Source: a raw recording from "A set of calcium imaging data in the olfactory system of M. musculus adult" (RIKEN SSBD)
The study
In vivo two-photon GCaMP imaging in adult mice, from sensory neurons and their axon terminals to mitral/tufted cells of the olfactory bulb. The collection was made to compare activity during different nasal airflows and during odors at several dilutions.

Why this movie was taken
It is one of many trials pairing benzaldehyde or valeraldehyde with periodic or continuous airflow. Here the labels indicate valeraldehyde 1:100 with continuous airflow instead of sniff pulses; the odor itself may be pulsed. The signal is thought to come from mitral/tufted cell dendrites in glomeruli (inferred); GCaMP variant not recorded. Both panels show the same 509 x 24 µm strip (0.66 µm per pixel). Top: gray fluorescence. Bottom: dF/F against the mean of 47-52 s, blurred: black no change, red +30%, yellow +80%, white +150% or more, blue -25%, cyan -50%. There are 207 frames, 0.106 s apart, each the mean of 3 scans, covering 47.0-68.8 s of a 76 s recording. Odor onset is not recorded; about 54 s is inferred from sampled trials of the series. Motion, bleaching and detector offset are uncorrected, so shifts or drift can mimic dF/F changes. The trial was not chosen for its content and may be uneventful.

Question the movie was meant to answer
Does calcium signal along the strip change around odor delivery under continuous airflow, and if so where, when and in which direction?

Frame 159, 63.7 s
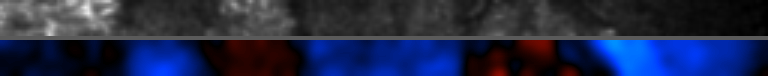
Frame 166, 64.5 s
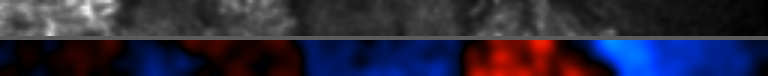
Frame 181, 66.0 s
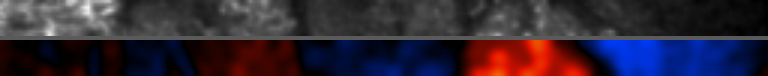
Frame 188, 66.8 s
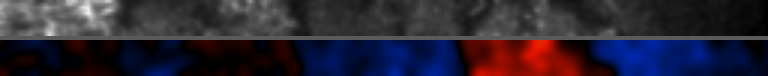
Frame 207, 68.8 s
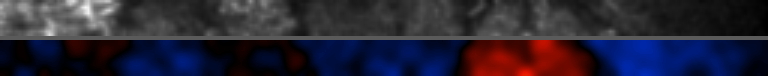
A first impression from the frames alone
A delayed weak plateau appears in the most excited pair while its neighbours are low. Frames: the pair dips about 10% at 62.3-62.8 s, then climbs over roughly 1-2 s and holds about 15-30% above baseline to the end, without the 0.6 s beat. The dip separates the plateau from simple GCaMP decay. Inference: lingering odor at sensitive receptors, network persistence or release from inhibition could cause it. It would be a glomerulus-specific trace of a recent odor lasting at least about 4 s. The notes report a raised pair in other continuous-airflow trials, so chance is unlikely, though a focus change repeated after strong activity is not excluded.

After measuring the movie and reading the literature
Post-odor glow returns in the strongest-responding glomeruli
In four of four continuous-airflow trials of one image strip, the most strongly excited patches stayed or became brighter than before the odor for the several seconds filmed afterwards; this looks like a known kind of odor after-effect, and its cause was not tested.

Missing tests first: there is no blank trial, reference fluorophore, stimulus or airflow record, or sensory-terminal imaging. The cause of this after-effect is therefore untested, and everything comes from one strip, presumably in one animal.

Two neighbouring patches, probably glomeruli filled with mitral/tufted dendrites (inferred), respond most strongly to valeraldehyde. The reader saw them dip after odor, then climb to a weak plateau while neighbours stayed low. That is correct. The pair falls to -8.5% at 62.7 s, is half-way up at 63.9 s and averages +21% from 65 to 68.8 s. Before odor, windows of that length never left +/-1%. The beat is strong during odor (0.21) and nearly absent in the plateau (0.013). Motion is sub-pixel, the left and textured patches stay flat, and a sideways shift explains none of the map. A small z-shift is not excluded.

The elevation repeats in 4 of 4 continuous trials, counting this one: +21% and +16% after valeraldehyde, +34% and +47% after benzaldehyde. The dip below baseline appears in only 2 of 4, both valeraldehyde. In the one aligned periodic trial the pair is raised for just 3-4 s.

The dip does not set the pair apart. In both valeraldehyde trials its neighbours dip and recover at nearly the same time, and subtracting neighbour A leaves the pair already 15-19% higher at the dip. A positive trace under a shared suppression fits. This covers 78-84% of the rise using A but only 44-46% using patch C. It does not explain benzaldehyde: there A covers 40-44% and the pair is still rising when the clip ends while A is nearly flat. In the periodic trial the pair falls while A and C recover.

Nor is the trace confined to the pair. After benzaldehyde the middle patches also rise by about 14%, although they respond more to valeraldehyde and end low after it. This argues against a focus change that merely follows strong activity.

Lingering input (about 45%) and circuit persistence (about 30%) remain open. A larger sniff-locked signal after odor in the periodic trial suits lingering input, but is one trial. The nearest paper I opened, PMC8059884, reports prolonged glutamate input after odor offset in some cases, and suppression accompanied by reduced input. An odor after-image and persistent mitral discharge are known by title; the after-image paper could not be opened. The source paper was not found. What may be new is only the form under continuous airflow: a repeatable new case of a known kind.

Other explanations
1. Focus change, motion or bleaching: about 5%. Against: sub-pixel drift; flat left and B patches; shift model R2 0.00-0.03 in 4 of 4 continuous trials; C is up after benzaldehyde (2 of 2) but down after valeraldehyde (2 of 2) in the same strip. For: structural correlation does fall in trial 29 (0.988 to 0.939) with 0.53 px drift, and a small z-shift is not excluded without a reference channel. 
2. GCaMP decay: rejected where the signal dips then rises (2 of 2 valeraldehyde). In benzaldehyde it keeps rising, also not decay. In periodic trial 31, which falls steadily, slow decay may contribute. 
3. Rebound after inhibition: about 12%. Against: in valeraldehyde A, C and R are suppressed more yet never exceed baseline; in benzaldehyde the pair rises with no dip below baseline. For: C and C2 in benzaldehyde dip slightly (-0.05) and then overshoot. 
4. Circuit persistence: about 30%. Not separable from lingering input here. For: slow growth in benzaldehyde. 
5. Altered airflow after odor: about 8%. Signals depend on flow: in trial 31 they collapse at about 73 s, presumably when flow stops. Against: post-odor pattern differs by odor under the same nominal flow. 
6. Optical spread from or into neighbours: cannot make the pair rise while surrounding patches are low in valeraldehyde; the rise seen in adjacent gap1 (+0.05 to +0.09 in valeraldehyde, +0.25 to +0.28 in benzaldehyde) may be spread from the pair through the 4 um blur.

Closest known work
Nearest opened: PMC8059884, glutamate imaging on mitral/tufted dendrites. Same: odor- and glomerulus-dependent temporal patterns, including prolonged increases returning slowly to baseline after odor offset, and suppression of mitral/tufted calcium nearly always accompanied by less glutamate. Differs: inhalation-driven sampling, and no dip-then-plateau in the passages read. Left as new: only the form under continuous airflow, a trace lasting to the clip end, with a dip first in 2 of 4 trials. 
Nearest by title, not opened: Patterson, Lagier & Carleton 2013 (PMC3761593; opening failed), odor representations 'persist as an odor afterimage'; Matsumoto et al. 2009, 'Odor-induced persistent discharge of mitral cells in the mouse olfactory bulb' (both seen in a check's reference list). They could already contain this result. 
PMC4219419 (opened): mitral cells occasionally show off-responses, none detected in almost 1000 tufted cell-odor pairs. PMC3578271 (opened): transient OFF responses in juxtaglomerular neurons. PMC3610170 (opened): sniff bursts at offset can give apparent offset responses; no beat here. PMC4585128 (opened): habituation for minutes after 30 s of odor, a different test. PMC5890244 and PMC6397952, opened: the passages read do not report a post-odor plateau.

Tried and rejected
Repeated frames and saturation; lateral motion and loss of structure; lateral-shift model; pure GCaMP decay in continuous trials; hidden beat in the plateau (the same measure finds 0.21 during odor); plateau proportional to resting brightness. 
Narrowed: the claim that the delay is mostly suppression lifting. It held for 2 of 2 valeraldehyde continuous trials with A as reference, only 44-46% with C, and did not hold for 2 of 2 benzaldehyde trials or the periodic trial. 
Could the processing produce it? Averaging 3 scans cannot make a seconds-long rise. dF/F without offset subtraction scales amplitudes and could exaggerate or shrink them, but not change sign; the gray panel, which does not use the dF/F division, shows the same dip and rise. The 4 um blur can spread signal into neighbours. The single-plane strip cannot exclude z-motion. The excerpt stops at 68.8 s of 76 s, so the end of the effect is unseen. ROIs were placed by eye on the averaged images and maps, not blind.

